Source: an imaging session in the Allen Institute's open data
# One neuron moves the spout, and its neighbours follow the approach

A mouse in this session could draw a water spout to its mouth by activating one chosen neuron in its motor cortex. Yet it collected ten of its first twelve rewards without a visible burst from that neuron. The trigger was set so low that flicker in the measurement walked the spout in, one step at a time. Only later did the neuron take over.

That low trigger helped pull apart three things the task normally ties together: the neuron's burst, the spout's movement and the water. The spout sometimes moved without a burst, and it often stalled part of the way in. Seen this way, the surrounding cells gave no detectable warning that a burst was coming, but they described its consequences in detail. Two appeared to follow the spout's movement. One was most active with the spout midway, and three switched on when it was almost within reach. Others came on in a rough sequence as the mouse drank, and one still reflected the reward ten seconds later.

## The circuit and the task

The cells lie 125 µm deep in primary motor cortex, in the upper part of layer 2/3. They are presumably excitatory pyramidal neurons, given the genetic line used to express the calcium indicator GCaMP6s. The experimenter picked 25 cells in a field about 0.8 mm wide, imaged about 19 times a second in a head-fixed, six-month-old male mouse. Activity is given here as a percentage above each cell's slowly changing baseline brightness. A "burst" is a calcium transient exceeding 100%, which probably reflects several spikes.

One cell, the conditioned neuron, controlled the spout. Each trial began with the spout withdrawing and, 0.2 s later, a sound cue. Whenever the cell's brightness exceeded a threshold, the spout advanced in steps of 0.68 mm, faster for a brighter signal. Nine steps within ten seconds brought it into position, and a lick then released water. The next trial waited until the cell had been quiet for half a second. The mouse completed 82 trials in 20 minutes and earned 37 rewards. Its tongue typically touched the spout 0.1 s after it arrived, so it was probably already licking during the final approach. Nearly four minutes of rest were recorded beforehand.

Unusually, every trial ended with a period of light stimulation, typically 2.5 s long, during which the cells could not be seen. The mouse had been injected with an unnamed virus, so the light may have excited or silenced cells. Its target is not documented and no trial went without it, so its effect is unknown.

From other work, mice can raise a conditioned neuron's activity within tens of trials while most nearby cells change little. In the published version of this task, a pole attached to the spout lets the whiskers feel its approach (Daie and colleagues, 2026, bioRxiv preprint).

## 1. The conditioned neuron took over from noise

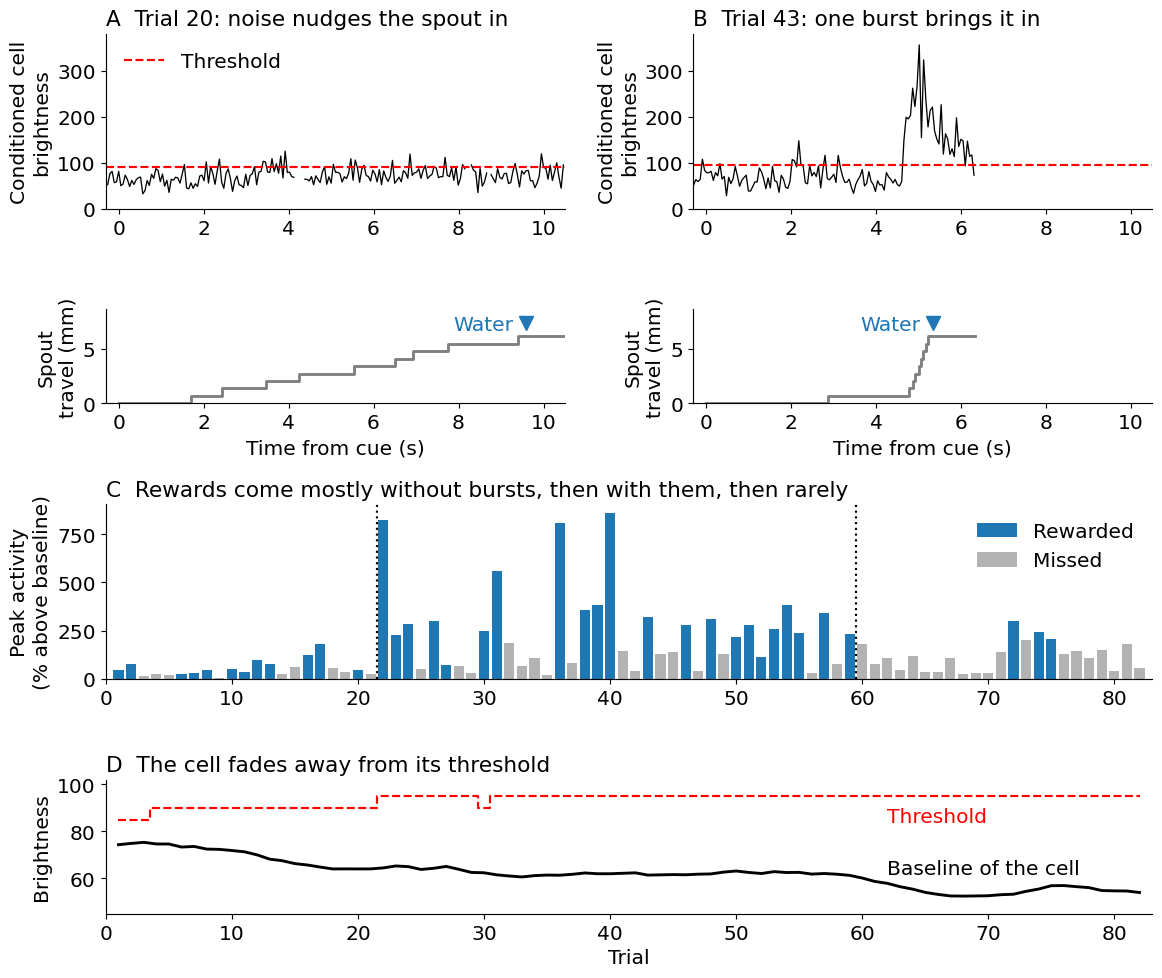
In the first 21 trials the threshold sat only about one standard deviation of noise above the quiet cell's brightness. About 16% of quiet image frames crossed it. Of the 162 steps in those trials, 70% came while the cell was quiet and only 4% during a burst. Another 20% came while the microscope's tracking had slipped off the cell altogether, as it did for about a quarter of this trial time. The spout crept in, and water arrived a median of 8.6 s after the cue (panel A).

The cell was capable of much more. In the pauses after trials 4 and 5, soon after the light, it produced four bursts of 430–840%, which earned nothing.

Around trial 22 the threshold was raised slightly, the image had dimmed, and noise was rarely enough. From then to trial 59, 21 of 22 rewarded trials contained a burst (panels B and C). The spout typically took eight of its nine steps in the final second, compared with two earlier, and the median wait fell to 4.8 s. The burst rate within trials rose from about 1 to 5.7 per minute, a change that survives allowing for the choice of dividing line (p ≈ 0.01). No other cell increased its mean activity in trials as much.

The success rate concealed all this: it was 57% before and 58% after.

Reinforcement of whatever input drives this cell would match the published result, but this session does not establish it. The cell already burst 3.3 times a minute at rest, which is not reliably below its later rate (p = 0.13), so the rise may be recovery from an unusually quiet start. Counting the pauses as well as the trials, the rise was smaller and uncertain, from 2.3 to 6.1 per minute (p ≈ 0.1). The bursts also showed little sign of a timed command. They were scattered from 0.1 to 9.9 s after the cue and were just as common between trials, at about 7 per minute, although the preceding light may have provoked some of those.

## 2. Control faded while the cell kept bursting

The mouse won only 3 of the last 23 trials. The conditioned neuron still burst 4.5 times a minute, but the median burst had shrunk from 255% to 142%. Bursts above 200%, roughly the size that brings the spout all the way in, fell from 4.1 to about 1 per minute.

The task had also become harder. The cell's baseline was 12% dimmer than in mid-session and 20% dimmer than in the first 21 trials (18% for the typical cell), while the threshold stayed high (panel D). An approximate replay of the late activity at mid-session brightness yields 9 to 12 successes instead of 3. The earlier success rate would have given about 13. Dimming could therefore explain most of the collapse.

The mouse had not lost interest in water. On its last three rewards it licked within about 0.1 s and produced 18 to 20 licks each time. Bleaching or an optical drift probably weakened the signal, but three other frequently active cells dimmed without their bursts shrinking. Whether the smaller bursts reflect fewer spikes, perhaps because effort had stopped paying, or poorer focus on this cell cannot be settled here.

## 3. Two apparent partners probably follow the spout

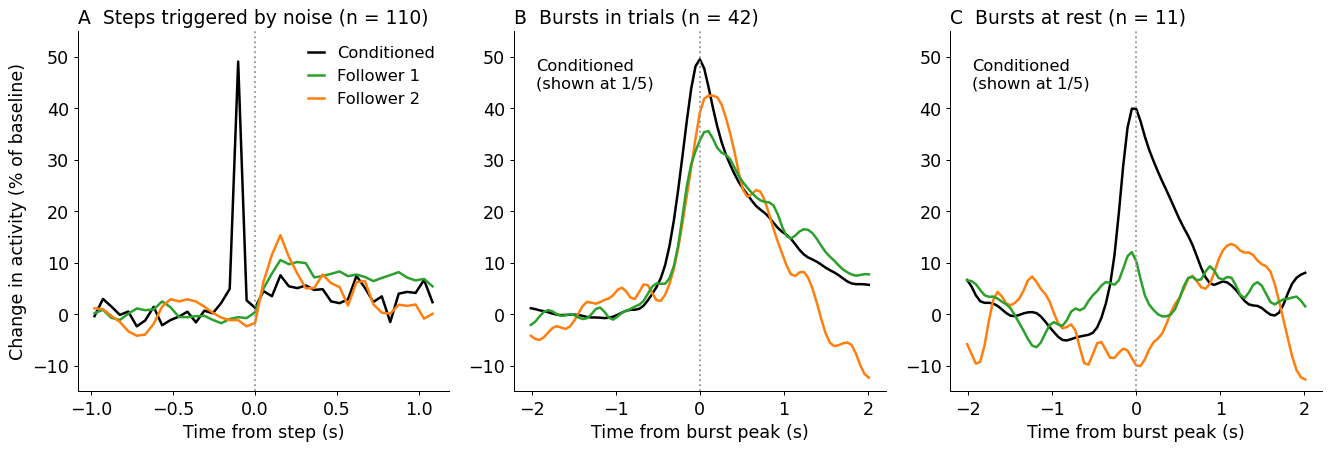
Two cells rose with the conditioned neuron's bursts during trials, by 31% and 35% (panel B). They did so on missed trials too, so water was not needed. During the 11 bursts at rest they changed by only +3% and −4% (panel C), though the second value is imprecise. The first follower's correlation with the conditioned neuron went from 0.05 at rest to 0.38 in trials. This looks like a new assembly forming around the rewarded cell.

The timing suggests a different route. Both followers rose about 0.1 s behind the conditioned neuron. Just before the spout's first step in a burst, the conditioned neuron had already risen by 89%, while the followers had risen by only 8% and 1%.

The noise-driven steps provide a direct test. Before 110 such steps, the conditioned neuron's average signal shows a blip lasting a single frame, far too brief for this slow indicator to have produced (panel A). Both followers nevertheless rose within about 0.15 s of the step. The first averaged 8% over the next half second, reliably more than the 3% of the typical cell. The second averaged 5%, which cannot be told apart from that shared rise. Its link to the spout is clearer at the start of trials. Both followers began to rise as the spout withdrew, and the second rose more after longer withdrawals (rank correlation 0.5).

The likely link thus runs outside the brain. The neuron moves the spout, the mouse feels or hears it, and the sensation or a quick movement in reply excites other motor cortex cells. Some internal coupling remains possible. The first follower's response roughly doubled late in the session (p = 0.05). Nine bursts with the spout stationary gave intermediate, statistically uncertain responses of 8% and 17%. Still, a correlation that appears during this task need not mean that cells have wired together.

## 4. Different cells take over as the spout nears the mouth

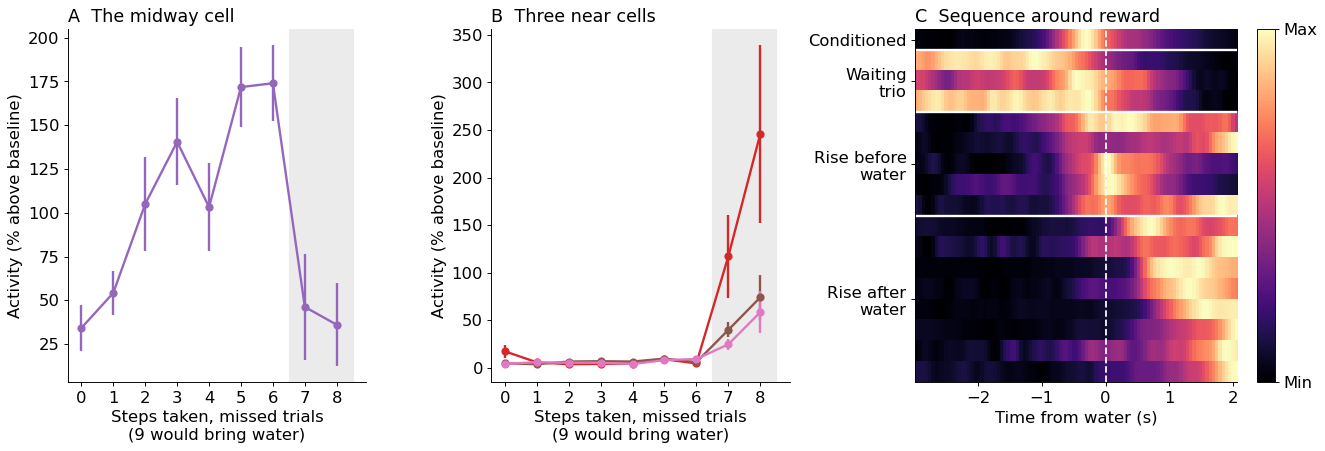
On the 45 missed trials the spout stopped at various distances and no water came. One cell, here called the midway cell, grew more active as the spout advanced. Over the time spent at each position, it averaged 34% before the first step and 173% at steps five and six, then 45% at steps seven and eight (panel A; bars show standard errors).

Three "near" cells did the opposite (panel B). Through the first six steps they averaged only 5–9%. From the seventh step, about 1.2 mm short of the reward position, they averaged 137%, 45% and 30%, and all three were about twice as active at the eighth step as at the seventh.

Elapsed time does not explain this. The midway cell's rise and fall, and each near cell's increase, all exceeded what was found when spout paths were swapped between trials (p ≤ 0.002). The midway cell did respond to single noise-driven steps, by about 18%, but it was not merely accumulating such responses. With the spout stationary for over two seconds, it still averaged 129% at intermediate positions, against 43% at distant ones.

The handover was less abrupt on single trials than these averages suggest. The near positions were visible on only ten missed trials, and one of them, with the midway cell silent throughout, supplied a third of that time. The strongest near cell averaged above 100% on only four of the ten. Adding rewarded approaches and counting each of 26 trials once, the midway cell fell from 133% to 86% across the seventh step (p = 0.008), and each near cell rose on 20 to 24 trials.

These cells could be reporting whisker contact at different distances. A switch in action seems at least as likely, from feeling for the spout to reaching for it with the tongue. The strongest near cell took about a second to get going after the seventh step, slow for a touch response, and sometimes waited for the eighth. The tongue touched the spout on only one missed trial, but licks that fell short would have gone unrecorded. Either way, this patch of cortex distinguishes a near miss from a distant one. Such a signal could help credit a burst that almost worked, although that role is a guess.

## 5. Arrival and drinking recruit cells in a rough sequence

Thirteen of the 24 other cells were more active shortly after water than late in missed trials, and two were less active. The thirteen reached half of their peak at times ranging from 0.7 s before the water to 1.3 s after it (panel C, where each row is scaled to its own range). Their order was broadly reproducible between random halves of the rewards, with a rank correlation of about 0.7. Five, including the near cells and the first follower, rose during the approach. The midway cell fell silent as the later ones came on.

Two late cells were exceptionally dependable. One averaged 177% during drinking and reached half height at 0.57 s. On half of the rewards, that time fell within a span of 0.1 s. The other averaged 95% and followed at 0.93 s. On 35 and 36 of the 36 visible rewards, respectively, they exceeded their highest value in the comparison period of any missed trial. With the spout near but dry they reached only 18% and 13%.

Either cell alone distinguished drinking from waiting with at least 99% accuracy on held-out trials. A randomly chosen cell gave 74%, three gave 87%, five gave 93% and eight gave 97%.

The mouse licked about seven times a second, so these cells may be following tongue movement, swallowing or the water itself. They responded strongly to the early rewards brought by noise, so they did not need a successful burst. They declined by about a quarter after those trials and then held up, as cells tied to the act of drinking might. Elsewhere, motor cortex pyramidal cells lost their reward responses over a week of conditioning (Lee and colleagues, 2022, eLife), a change too slow for one session to test.

## 6. A resting trio comes apart in the task

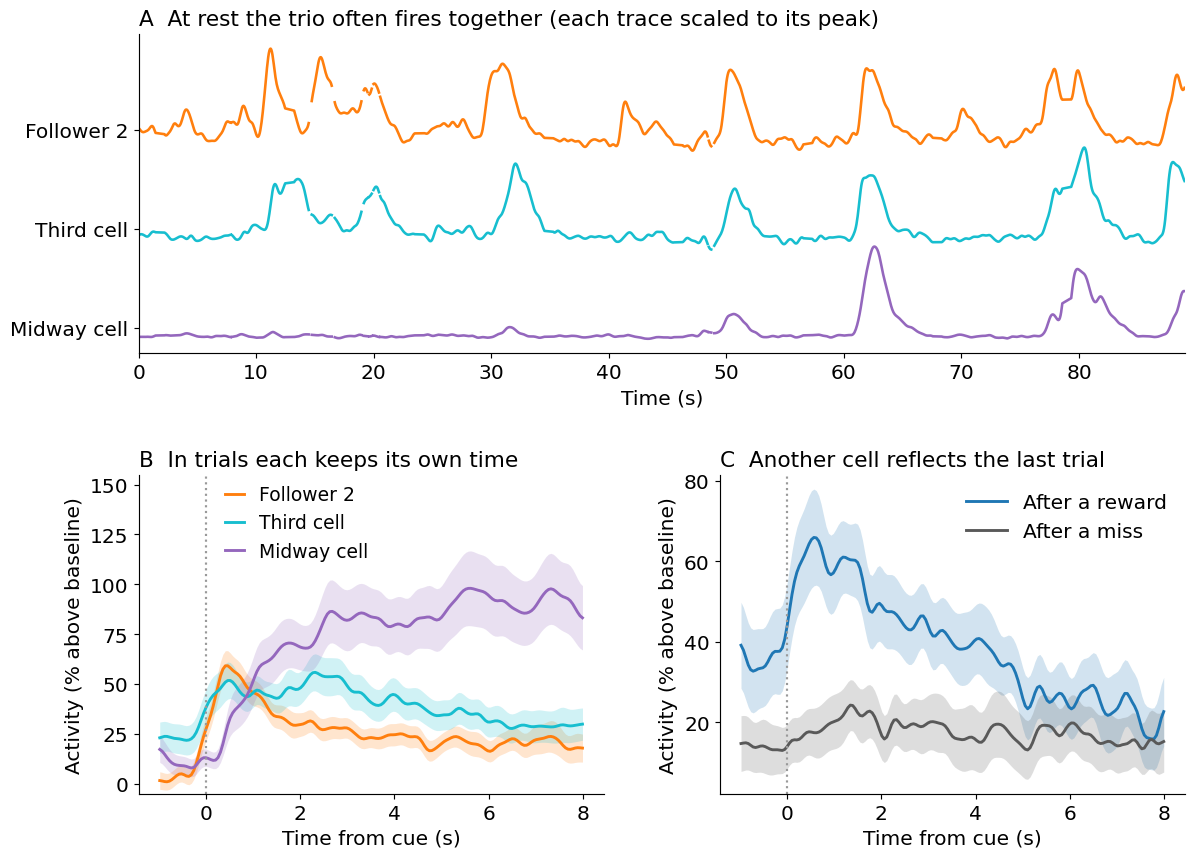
At rest, the three most tightly linked cells were the midway cell, the second follower and one more. They often fired together in episodes lasting a few seconds (panel A shows a clear stretch), with overall pairwise correlations of 0.48 to 0.60. The typical pair managed 0.13. The trio produced 48 bursts in 203 s of usable rest. The five strongest drinking cells produced two between them.

In the task, all three members became active at the start of a trial and subsided during drinking, but each kept its own time (panel B; shading shows standard errors). The follower peaked 0.5 s after the cue and increased on 92% of trials. The third cell had a broad plateau, highest near 2 s. The midway cell built up over several seconds as the spout advanced.

Their correlations within trials fell to 0.04–0.24, although they fluctuated nearly as much as before, so they are not one cell measured three times. The difference remained after discounting the signal common to all cells.

Across all pairs, the resting pattern of correlations resembled the task pattern only modestly (r = 0.33, against 0.70 between alternate trials and about 0.5 between halves of the rest). Rest thus grouped three cells that later shared the waiting period, but did not reveal how they would divide it up. A plausible guess is that the trio shares an input tied to whisking or fidgeting. That input would dominate at rest, whereas in the task each cell would also receive its own information about the cue and the spout.

## 7. The cells reflect the last trial but give no detectable forecast of the next

One cell had no positive response during drinking, yet was more active in the following trial. Over roughly the first four seconds it averaged 49% after a reward and 20% after a miss (panel C; 28 and 40 trials). The gap was already present before the cue, and it narrowed as the session went on. The cue came about seven seconds after the water, with the light stimulation in between, so the difference lasted until some eleven seconds after the reward.

This cannot be simply lingering indicator, because the activity climbed anew at the cue. The long withdrawal of the spout after a reward is an unlikely cause, since near misses involve almost the same withdrawal and were followed by only 22%. Slow drift fits poorly too. The cell's activity correlated with the previous outcome at 0.47, but with the outcome before that at only 0.12 and with the current outcome at 0.09.

Around the cue, the 24 cells together revealed the previous outcome with 97% accuracy, helped by cells still active after drinking. They predicted the coming outcome with 51% accuracy, which is chance. They also failed to predict reliably, about a second ahead, that the conditioned neuron would burst (57%, p = 0.14).

Layer 2/3 cells that report success or failure are known from reaching tasks (Levy and colleagues, 2020, Neuron). This cell might hold such a record, or it might follow a posture or mouth movement that outlasts drinking. The failure to forecast is weaker evidence. The published study of this task, with hundreds of cells in view, placed important changes in neurons active before the trial begins, and a sample of 24 could easily miss them.

## What this session supports

These are hand-picked cells in one mouse, so the fractions are not a census of motor cortex. Small responses may include light from surrounding fibres. Measured brain movement, sampled about once a second, explained at most about 8% of the variance in the ten main cells checked. Body and whisker movements were not available, and they remain the main alternative to calling any of these cells sensory or mnemonic.

Among these cells, the conditioned neuron's burst emerges as a fairly solitary event, and most of the organised activity around it comes afterwards. Movement of the spout, its distance, drinking and the previous outcome showed up in partly overlapping sets of cells. Much of the feedback that learning would need is therefore present in the same patch of cortex as the cell that has to change. Whether the circuit uses it for that purpose is untested.

